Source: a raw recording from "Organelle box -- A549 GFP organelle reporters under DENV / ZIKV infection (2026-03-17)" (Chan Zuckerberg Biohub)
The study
Live A549 human lung adenocarcinoma cells, each well carrying one GFP-tagged organelle marker, were imaged in 3D every 6 h on a spinning-disk confocal in two uninfected wells, one dengue-virus well and one Zika-virus well.

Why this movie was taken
It is one of 8 Zika fields (well D1) with the NPM1 marker, in a collection that allows organelles to be compared between infected and uninfected wells; it was not chosen for what it shows. Left: GFP-tagged NPM1, a nucleolus marker, as a maximum projection that may not span the cells' whole depth (gamma 0.7; the brightest parts can saturate). Right: label-free phase, reconstructed from brightfield, one plane. Scale 0.353 µm per pixel. Five frames, at 0, 6, 12, 18 and 24 h after the first frame; filming began a few hours after virus was added, exact delay and dose not given. No channel reports which cells are infected. Cells can move, divide or detach unseen between frames. Contrast is fixed; bleaching, drift and focus are uncorrected. Fields of one well may overlap and are not independent replicates.

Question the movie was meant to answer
Do the NPM1 signal, the nuclei, or the cells' shape and number change over 24 h in the Zika-virus well, and does any change differ from that in the uninfected and dengue wells?

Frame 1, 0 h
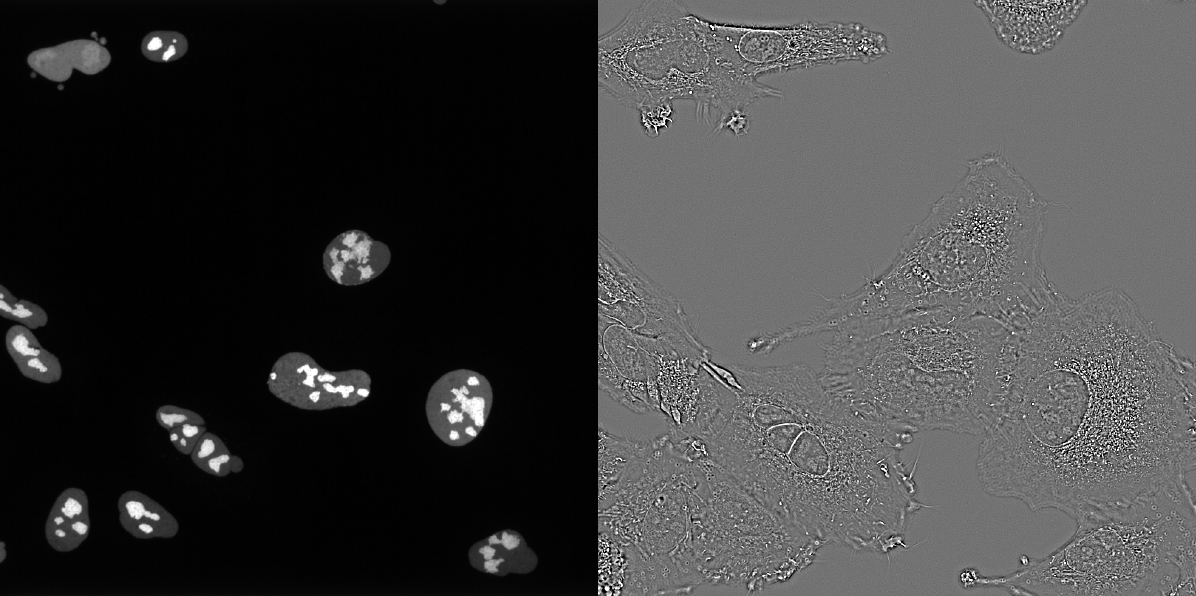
NPM1 is an abundant nucleolar protein that shuttles between compartments. Its pentamers bind rRNA and arginine-rich proteins to form the nucleolus's outer granular layer, where ribosomal subunits are assembled. The condensate exchanges with a dilute nucleoplasmic pool, and from other work, blocked rRNA synthesis or other nucleolar stress can shift NPM1 into that pool. Zika virus replicates on ER membranes in the cytoplasm, but flavivirus capsid proteins can also enter nucleoli, so this marker tests whether infection reaches the ribosome factory.

Most nuclei here hold several compact or irregular, NPM1-rich nucleoli over a dim nucleoplasm, consistent with active ribosome production. The cells are flat and spread at low density, with granular cytoplasm, thin protrusions and no obvious mass rounding. The population is already uneven, however. One upper-left nucleus carries NPM1 almost diffusely, with small NPM1-positive bodies beside it, probably micronuclei or blebs; its visible interphase outline argues against mitosis, and nucleolar stress is one possibility. Elsewhere, one cell has closely apposed nuclei or nuclear lobes, and several nuclei bear bulges without nucleoli, probably reflecting faulty division or a weakened envelope.

Virus has been present for hours and infection is unmarked, so these abnormalities cannot be assigned to Zika; they are the baseline for later changes.

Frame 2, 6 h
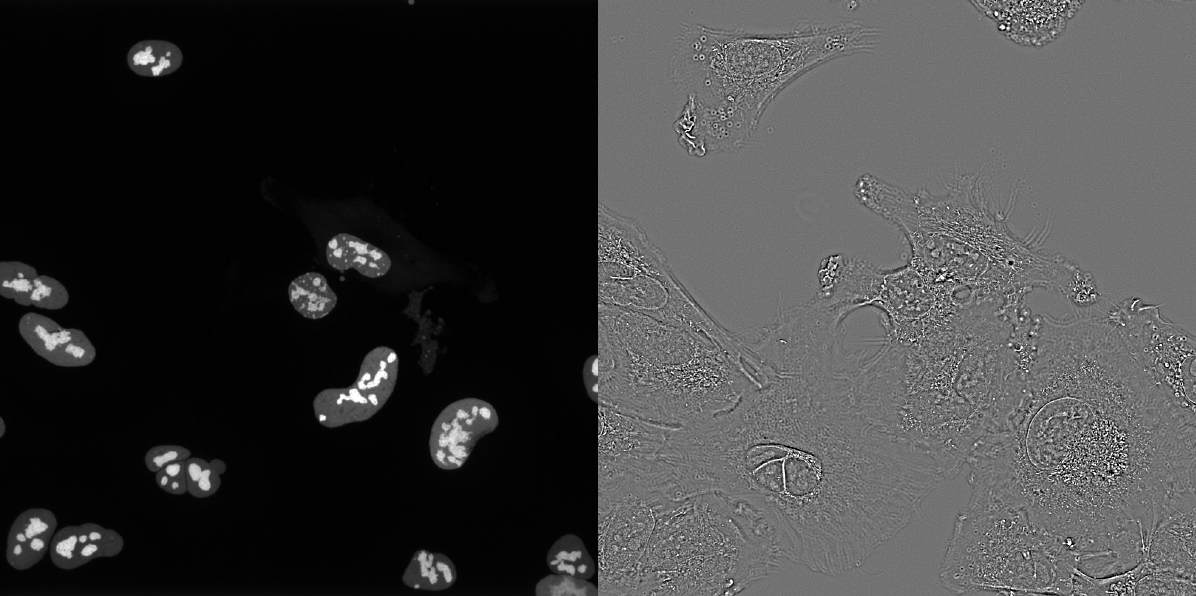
Most cells keep NPM1 condensed in their nucleoli, so ribosome production shows no field-wide sign of collapse. The clearest change is in the central cell: where one bulged nucleus lay, two smaller nuclei now sit close together, both dotted with tiny NPM1 foci around irregular nucleoli. Together they hold about 1.2 times the NPM1 signal of the earlier nucleus, and a faint NPM1 haze fills the spread cell around one of them. This fits a division between frames, with NPM1 released in mitosis still being reimported and gathered from small precursors into nucleoli; paired nuclei in an uninfected well show the same haze and foci. Migration, nuclear leakage or stress could also explain it. A ragged, faintly NPM1-positive scrap over granular material nearby is probably a cell fragment.

The cell with diffuse NPM1 is gone; it may have died, detached or crawled out of view. The apposed nuclei are a stable cluster of three compartments with a persistent bleb, so that cell has probably not divided.

The large nucleus on the right is now kidney-shaped around granular cytoplasm. In a glioma line, Zika's perinuclear replication compartment bends the nucleus into a concave bean (PMC8699624), but a crowded centrosomal region could do so without infection.

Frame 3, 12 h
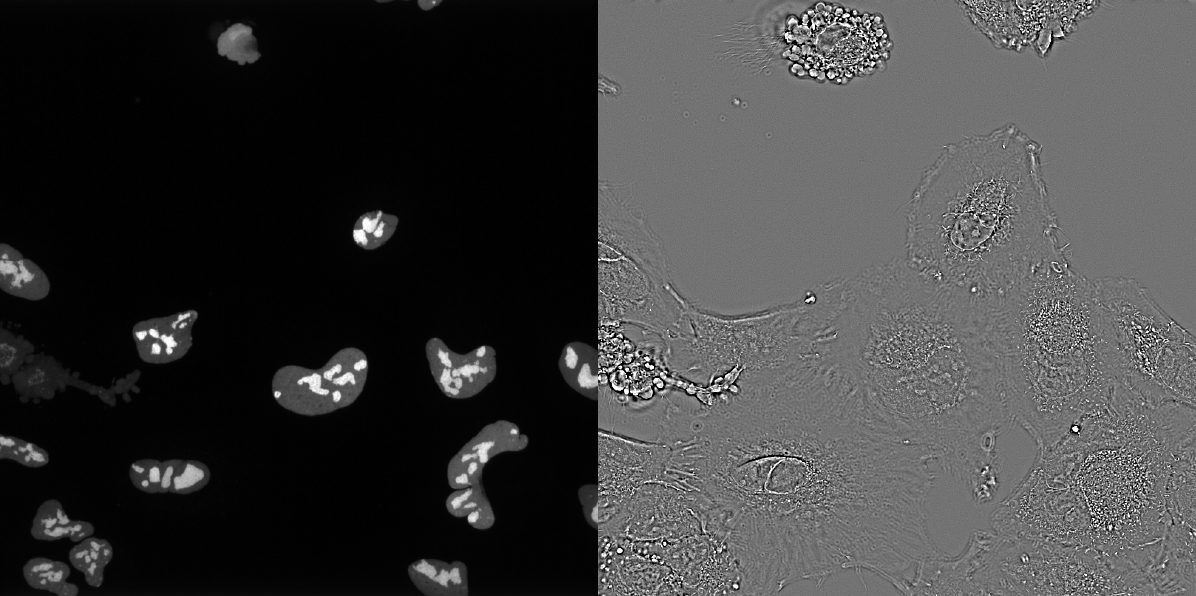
One cell at the left edge now appears to be dying, while most others keep their ribosome factories. It is a mass of blebs holding only faint NPM1, spread into its process, probably through nuclear leakage. The isolated upper cell, probably the one spread there at 6 h, has contracted into a blebbing body with retraction fibres. Its NPM1 fills a crumpled nucleus without distinct nucleoli. Mitosis also disperses NPM1, but here the signal stays within a nucleus-like body, so apoptosis or severe stress is more likely. Its fate stays open, because heavily blebbing cells also occur in an uninfected well and blebbing can be reversible. Zika could cause either state, but so could ordinary turnover.

At lower left, three lobed nuclei with scattered small nucleoli occupy the place of two smooth ones, which fits a division with poor nuclear shaping, or an exchange of cells.

The central bean-shaped nucleus keeps its nucleolar pattern. In the three-compartment cell, two touching nucleoli seem to have merged, as liquid-like condensates can. The small upper-central nucleus, possibly one of the paired nuclei, now has few large nucleoli and no surrounding haze, modestly supporting post-mitotic reassembly.

The kidney-shaped nucleus, probably the same one, now curls farther around granular cytoplasm and has pinched lobes. Something may be deforming it, but its nucleoli persist.

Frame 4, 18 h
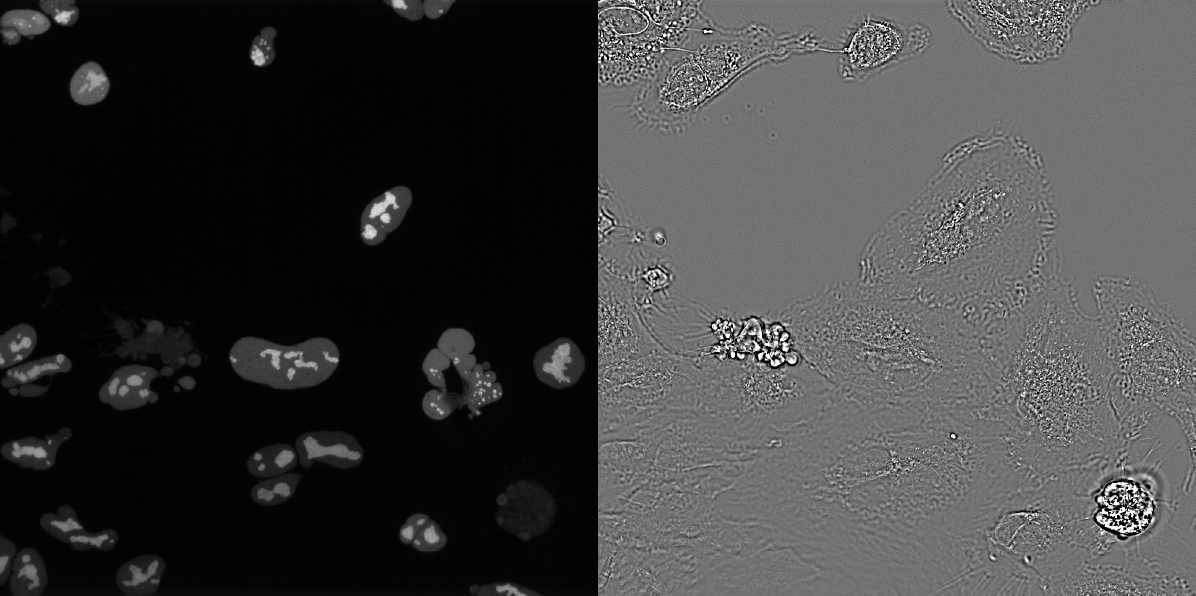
Nucleolar organization has now broken down in one cell on the right, while most neighbours keep condensed nucleoli. Its nucleus is a ring of smooth lobes around granular cytoplasm, with NPM1 mostly diffuse or in tiny, partly ring-like foci and faint strands crossing the gap. The cell stays spread, so this is not late apoptosis. Mitotic exit without proper segregation could leave such lobes and small nucleolar precursors; severe nucleolar stress is the alternative. The ring lies where the kidney-shaped nucleus's neighbour was, so I cannot claim continuous deformation.

A rounded cell at lower right, where that kidney-shaped nucleus had curled, holds faint, dispersed NPM1. Its coarse body and NPM1-bearing blebs favour death, since a mitotic-looking cell in an uninfected well is smooth with even NPM1, though mitosis remains possible. Faint NPM1 fragments around a blebbing body at left suggest nuclear disintegration, perhaps of the cell failing at 12 h.

Where the upper blebbing cell lay, a small spread cell with a blebbed nucleus now has NPM1 foci beside a compact nucleolus. It may have recovered from blebbing, or another cell may have moved in. Cells entering from the upper left include one nucleus with high nucleoplasmic NPM1 and only small foci.

The central nucleus keeps its branched nucleolar pattern. Its nucleoli look thinner and dimmer, but this frame is softer in focus, so that is not evidence of nucleolar loss. Zika's role remains unresolved.

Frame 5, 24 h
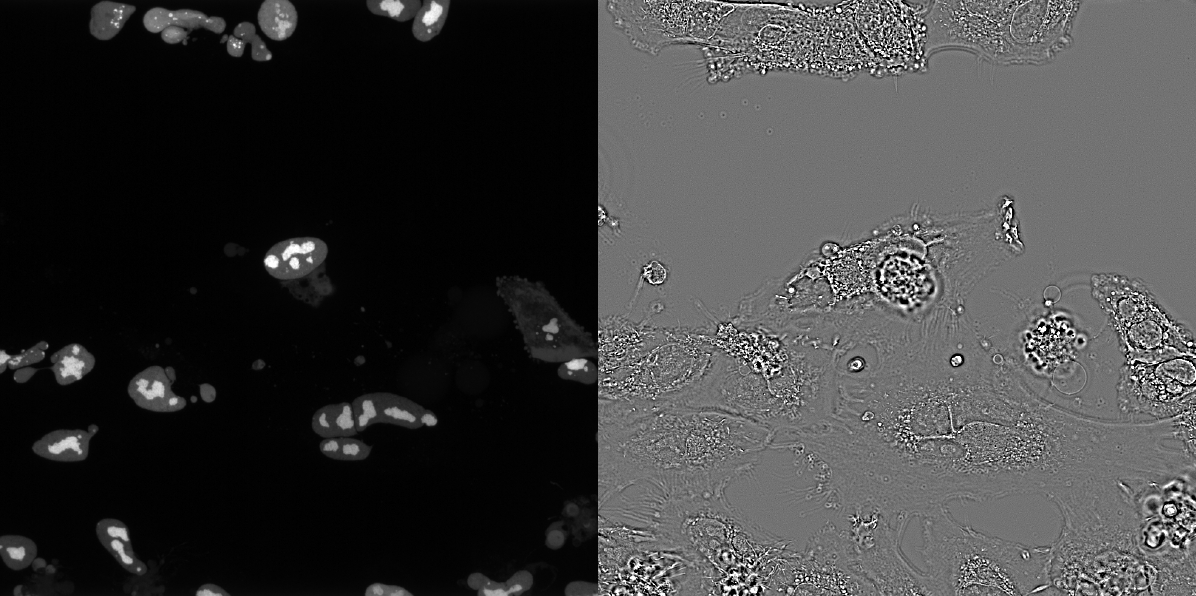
Nuclear containment of NPM1 has now failed in one right-edge cell: NPM1 fills its still-spread cytoplasm, leaving only a small nucleolar remnant. Envelope rupture or failed nuclear import could release the nucleoplasmic pool this way. Recent mitotic exit is less likely, because the cell has blebbed margins and no scattered nucleolar precursors. An uninfected well also holds a blebbing cell with cytoplasmic NPM1 and nucleolar remnants, so this state is not specific to Zika.

The ring-shaped and central bean-shaped nuclei are no longer identifiable. Near the former ring, a blebbing body almost without NPM1 bears thin-walled balloons, and faint rounded pools of NPM1 lie beside it. This suggests a swollen, dying cell leaking its nuclear pool, though whether it was the ring cell is unknown. At lower right, faint NPM1 fragments beside a blebbing body make death likelier than mitosis if this is the rounded cell from 18 h.

Along the upper edge, several lobed or fragmented nuclei now hold mostly diffuse NPM1 with tiny foci, enriched only about 2.4 to 3.3 times over nucleoplasm against 5 to 6 in a typical nucleus. Faulty segregation or nucleolar stress could produce this.

In the upper-central cell, bright nucleoli persist beside a vesicle-packed body holding faint NPM1 punctuated by unlabelled holes. It is probably overlying or engulfed debris, although Zika can vacuolate cytoplasm in other work. The three-compartment cluster persists with reshaped nucleoli.

Damage is thus cell-by-cell, without field-wide nucleolar collapse. Attributing it to Zika requires infection labelling.

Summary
NPM1 binds rRNA and ribosomal proteins and condenses into the nucleolus's granular layer, while a dilute pool stays in the nucleoplasm behind the nuclear envelope. The marker therefore reports both nucleolar assembly and nuclear containment.

At 0 h most cells had compact nucleoli, but one nucleus was diffuse and several were bulged. By 6 h two smaller nuclei with tiny NPM1 foci lay where one had been, suggesting an unseen division. At 12 h a left-edge cell was blebbing with little NPM1, so it was probably dying; an upper contracted cell's fate is uncertain. At 18 h one nucleus formed a lobed ring with mostly diffuse or punctate NPM1, and a rounded cell held little NPM1. At 24 h NPM1 filled one spread cell's cytoplasm, NPM1-poor blebbing bodies lay nearby, one beside leaked NPM1, and lobed nuclei with weak nucleoli lined the upper edge. Most nuclei still kept nucleoli, so failure was cell-by-cell.

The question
The movie answers this partly. NPM1 distribution, nuclear shape and cell shape changed in individual cells, but typical nucleolar enrichment hardly did: about 6-fold at 0 h and 5.5-fold at 24 h, against 5.6 to 6.8 in the five comparison fields. The 18 h dimming accompanied softer focus and partly recovered.

Growth differed most. NPM1-positive area rose only about 9% here, with roughly 13 nuclear objects becoming 16. It rose 82 to 127% in three uninfected fields, 122% in one dengue field and 43% in another Zika field. Small NPM1 fragments rose from 2 to 10, against 1 to 4 elsewhere at 24 h. Fewer divisions, more death or outward migration could each stall this field. Because the other Zika field grew, and each condition has only one or two wells, this is not a proven Zika effect.

Uninfected fields also contained diffuse nuclei, bulged or lobed nuclei, a blebbing cell and cytoplasmic NPM1, so no single abnormality identifies infection. The observed window is early: A549 cultures given a higher Zika dose began rounding at about 24 h after infection and detached by about 60 h (PMC9431523), and this dose is unknown.

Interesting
1. Nuclei curled around granular cytoplasm at 6 and 12 h, and a ring appeared at 18 h. Zika builds a doughnut-shaped ER compartment that bends nuclei (PMC8699624), and its replication sites gather on one side of the nucleus in A549 cells (PMC13288479). An enlarged centrosomal region or failed mitosis could do the same. The shapes are clear; continuity and cause are uncertain. Faster imaging with viral dsRNA, centrosome and lamin labels would separate these.

2. Lobed nuclei and small nuclear bodies at 18 and 24 h contain uneven NPM1, some only tiny foci. Missegregation may leave compartments without rDNA; Zika increases abnormal mitoses in neural progenitors (PMC5180086) and reduces nucleolar NPM1 there (PMC5709411). I am moderately confident in the pattern, but not in its cause. Histone-labelled lineage tracking, rDNA FISH and nascent-RNA labelling would test it.

3. At 24 h one cell stayed spread while NPM1 filled its cytoplasm. Envelope rupture or failed import could explain this, with mitotic exit less likely. The relocation is clear, but it also occurs without virus. A nuclear-import reporter and a rupture sensor, imaged every few minutes and followed by viral-antigen staining, would distinguish the mechanisms.

